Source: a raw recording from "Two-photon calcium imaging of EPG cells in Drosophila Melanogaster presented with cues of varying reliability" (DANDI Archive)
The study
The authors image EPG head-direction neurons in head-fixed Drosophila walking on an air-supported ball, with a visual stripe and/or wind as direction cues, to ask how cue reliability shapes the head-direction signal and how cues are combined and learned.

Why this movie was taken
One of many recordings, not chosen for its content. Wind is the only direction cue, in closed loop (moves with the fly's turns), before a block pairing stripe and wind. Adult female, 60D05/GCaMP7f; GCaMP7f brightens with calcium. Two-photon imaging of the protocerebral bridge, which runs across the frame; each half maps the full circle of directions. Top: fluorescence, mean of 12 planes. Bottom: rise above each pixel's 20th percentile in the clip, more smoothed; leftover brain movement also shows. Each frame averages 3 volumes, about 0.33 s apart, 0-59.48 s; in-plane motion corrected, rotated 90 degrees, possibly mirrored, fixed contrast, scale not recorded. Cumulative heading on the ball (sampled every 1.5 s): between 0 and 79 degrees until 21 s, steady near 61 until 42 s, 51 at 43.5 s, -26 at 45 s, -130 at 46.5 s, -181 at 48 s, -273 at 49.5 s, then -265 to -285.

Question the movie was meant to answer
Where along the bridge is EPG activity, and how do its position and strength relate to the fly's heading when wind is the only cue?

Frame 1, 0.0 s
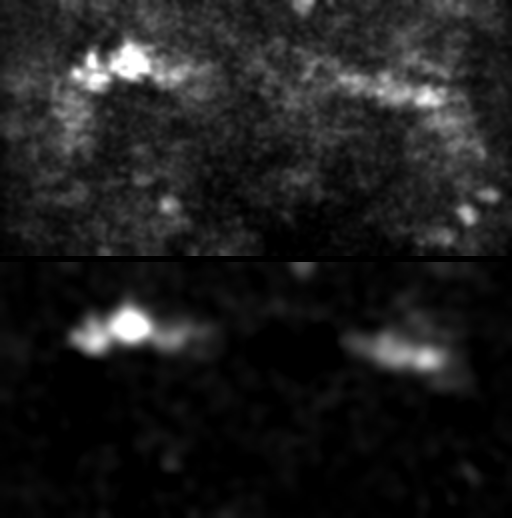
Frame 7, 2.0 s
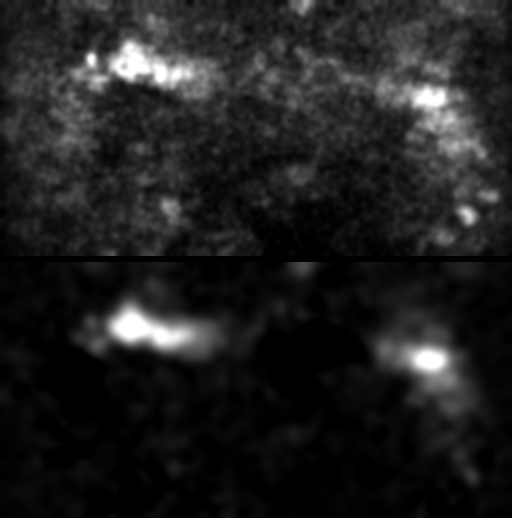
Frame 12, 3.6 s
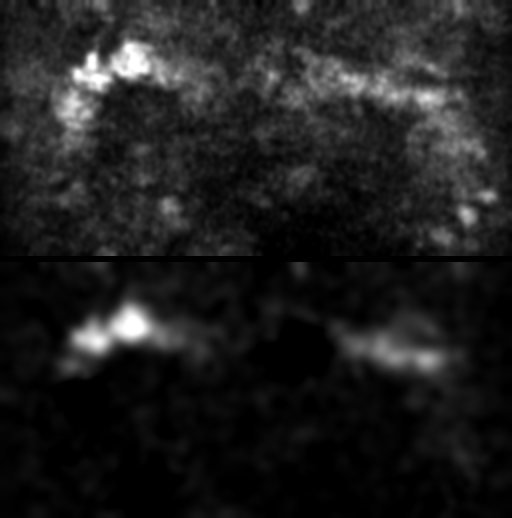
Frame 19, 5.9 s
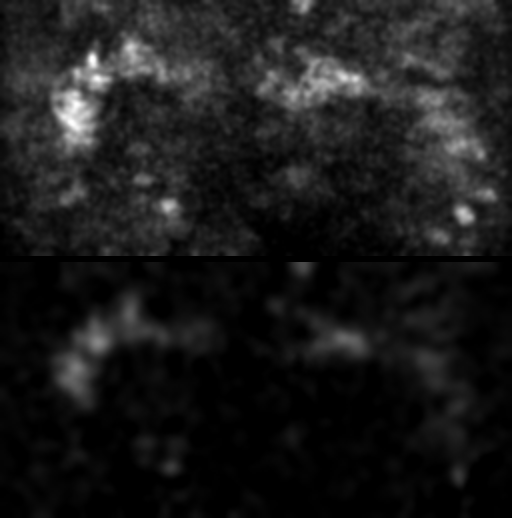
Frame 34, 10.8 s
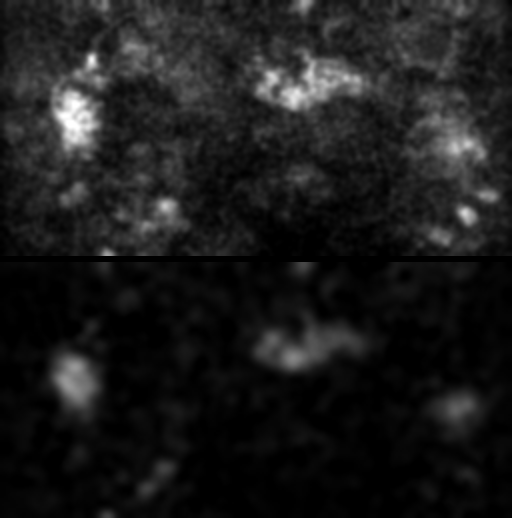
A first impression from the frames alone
The compass changes its offset from heading by about 100 degrees with little matching turn, then keeps the new offset. Frames show both copies moving together by about three glomeruli between about 2 and 6 s, while reported heading rises by about 40 degrees at most. After that the bump follows heading for the rest of the clip, including a nearly full turn. The rise signal dims as the bump arrives (5.9-8.5 s), though a high percentile baseline at the new site exaggerates this. Inference: a badly aligned compass is pulled into line by the wind, or it drifts and happens to settle. The lasting offset afterwards makes random drift alone less attractive. Movement through neighbouring glomeruli, rather than fading at one site and appearing at another, would suit a continuous attractor being dragged by a cue.

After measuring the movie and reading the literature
Fly compass briefly slips, then realigns with heading
In one event in one fly, the brain compass pointed very roughly 100 degrees (45-95 on another calibration) away from the direction it used for the rest of the minute, then slid back into line through neighbouring columns within a few seconds while the recorded heading changed by only about 40 degrees.

EPG neurons carry the fly's sense of direction as a bump of activity that appears twice along the protocerebral bridge. The first reader saw both copies move about three glomeruli early in a wind-only clip while the fly hardly turned, and proposed a lasting change of offset pulled in by wind. The tests that would decide the cause (full-rate heading, the whole recording, jumping the wind) could not be run. What follows is one event in one fly.

The movement is real. Decoding each half separately, the bump moves about 130 degrees between 2.0 and 5.9 s while heading rises by about 40, and the halves agree to a median of 7 degrees. It runs through neighbouring columns: no mixture of start and end reproduces the in-between profile, just as in the fly's genuine fast turn at 44 s. Afterwards the bump follows heading through about 335 degrees.

The event stands out. Of 87 overlapping 4.5 s windows with little turning in four decodable movies, five show a mismatch of 60 degrees or more. Three are this event; two are a single event in fly 30, which fades in place after a fast turn. The same fly with stripe and wind shows none in 24. So there is no clean repeat.

Several results count against the first account. The mismatch is about half as large when the clip opens, grows because the bump moves against the turn, and closes by 6-7.5 s; slip and return fits as well as a new offset. "100 degrees" equates distance along the bridge with angle: calibrated against the real turn, the mismatch is about 0, then 60-95, then 35-60. The later offset also wanders, by about 40 degrees at rest and by up to 75 in the fast turn under some decoders, more with ranks.

Could processing have made it? Averaging three volumes blurs only 0.33 s. A constant timing error is rejected. Off-bridge texture is less like its later self at 0-7 s, with shifts of 1.5-3 pixels, but texture drops equally in the real turn, and such shifts cannot carry both copies three glomeruli. Depth reweighting in the 12-plane mean was not tested. The excerpt hides what came before, and 1.5 s heading samples could hide turns. The 20th-percentile baseline exaggerates the dimming on arrival.

The clip starts about 480 s into a roughly 600 s block, so wind onset is not the trigger. The source paper pools such variation as offset scatter. Larger slow shifts between bump and heading were already described in darkness (PMC5440168). What is left is one time-resolved example under wind.

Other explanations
(a) Unanchored drift that happens to settle: about 15%. The slide at rest supports some drift; lasting tracking through a 335 deg turn counts against.
(b) Heading not captured at 1.5 s sampling, or ball readings that miss real turns: about 15%. Sampled points themselves mismatch, and the bump stays within a limited range at 0-4.5 s, but full-rate heading was not available. A constant delay of 1.5-2 s improves the 0-8 s match only to 0.87 and spoils the later turn (0.97 down to 0.67-0.75), so a fixed clock error is rejected.
(c) Uneven position-to-heading calibration plus calcium lag: about 10% as the whole cause, and probably part of the 100 deg.
(d) Motion, focus, projection or baseline artefact: about 5% for the sweep. Texture is lower at 0-7 s, but equally low in the real turn. A 1.5-3 px shift cannot move both copies 3 glomeruli in matching directions along the map. A plane mean could reweight columns at different depths, which was not tested plane by plane. The dimming at arrival is partly baseline, since the destination is the resting site for most of the clip.

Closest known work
Nearest: PMC5440168 (opened, passages): the EPG bump follows heading in darkness with drift and "larger, low frequency shifts between the two, as reported previously (Seelig and Jayaraman, 2015)". Same: offset shifts without a matching turn. Differs: darkness, no wind. Left as new: only one time-resolved example under steady wind.
PMC12321575 (opened): same data. Same: offset variability under wind, bump moved by cue shifts. Differs: shifts there are imposed, and spontaneous ones are pooled.
PMC9729112 (opened, passages): slow representational drift of EPG tuning in controls. Differs: long timescale, visual cue.
PMC10060160 (opened, passages): mouse head-direction cells drift in the dark and reset when a cue reappears. Same: realignment over seconds. Differs: mouse, visual cue returning.

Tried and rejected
Constant clock error. Fade-and-appear instead of sweep. One-sided movement or one decoder choice, though the rank version delays recovery. Wind or block onset as trigger. Fly 30's 34 s event as a replicate: its old site fades while the new one glows only weakly. Flies 36 and 38 as controls: not decodable. Focus or tissue shift as sole cause: present but small, and similar in the real turn. Searches found no report of spontaneous slip and return under steady wind; several classic EPG papers did not come up, so absence is weak evidence.

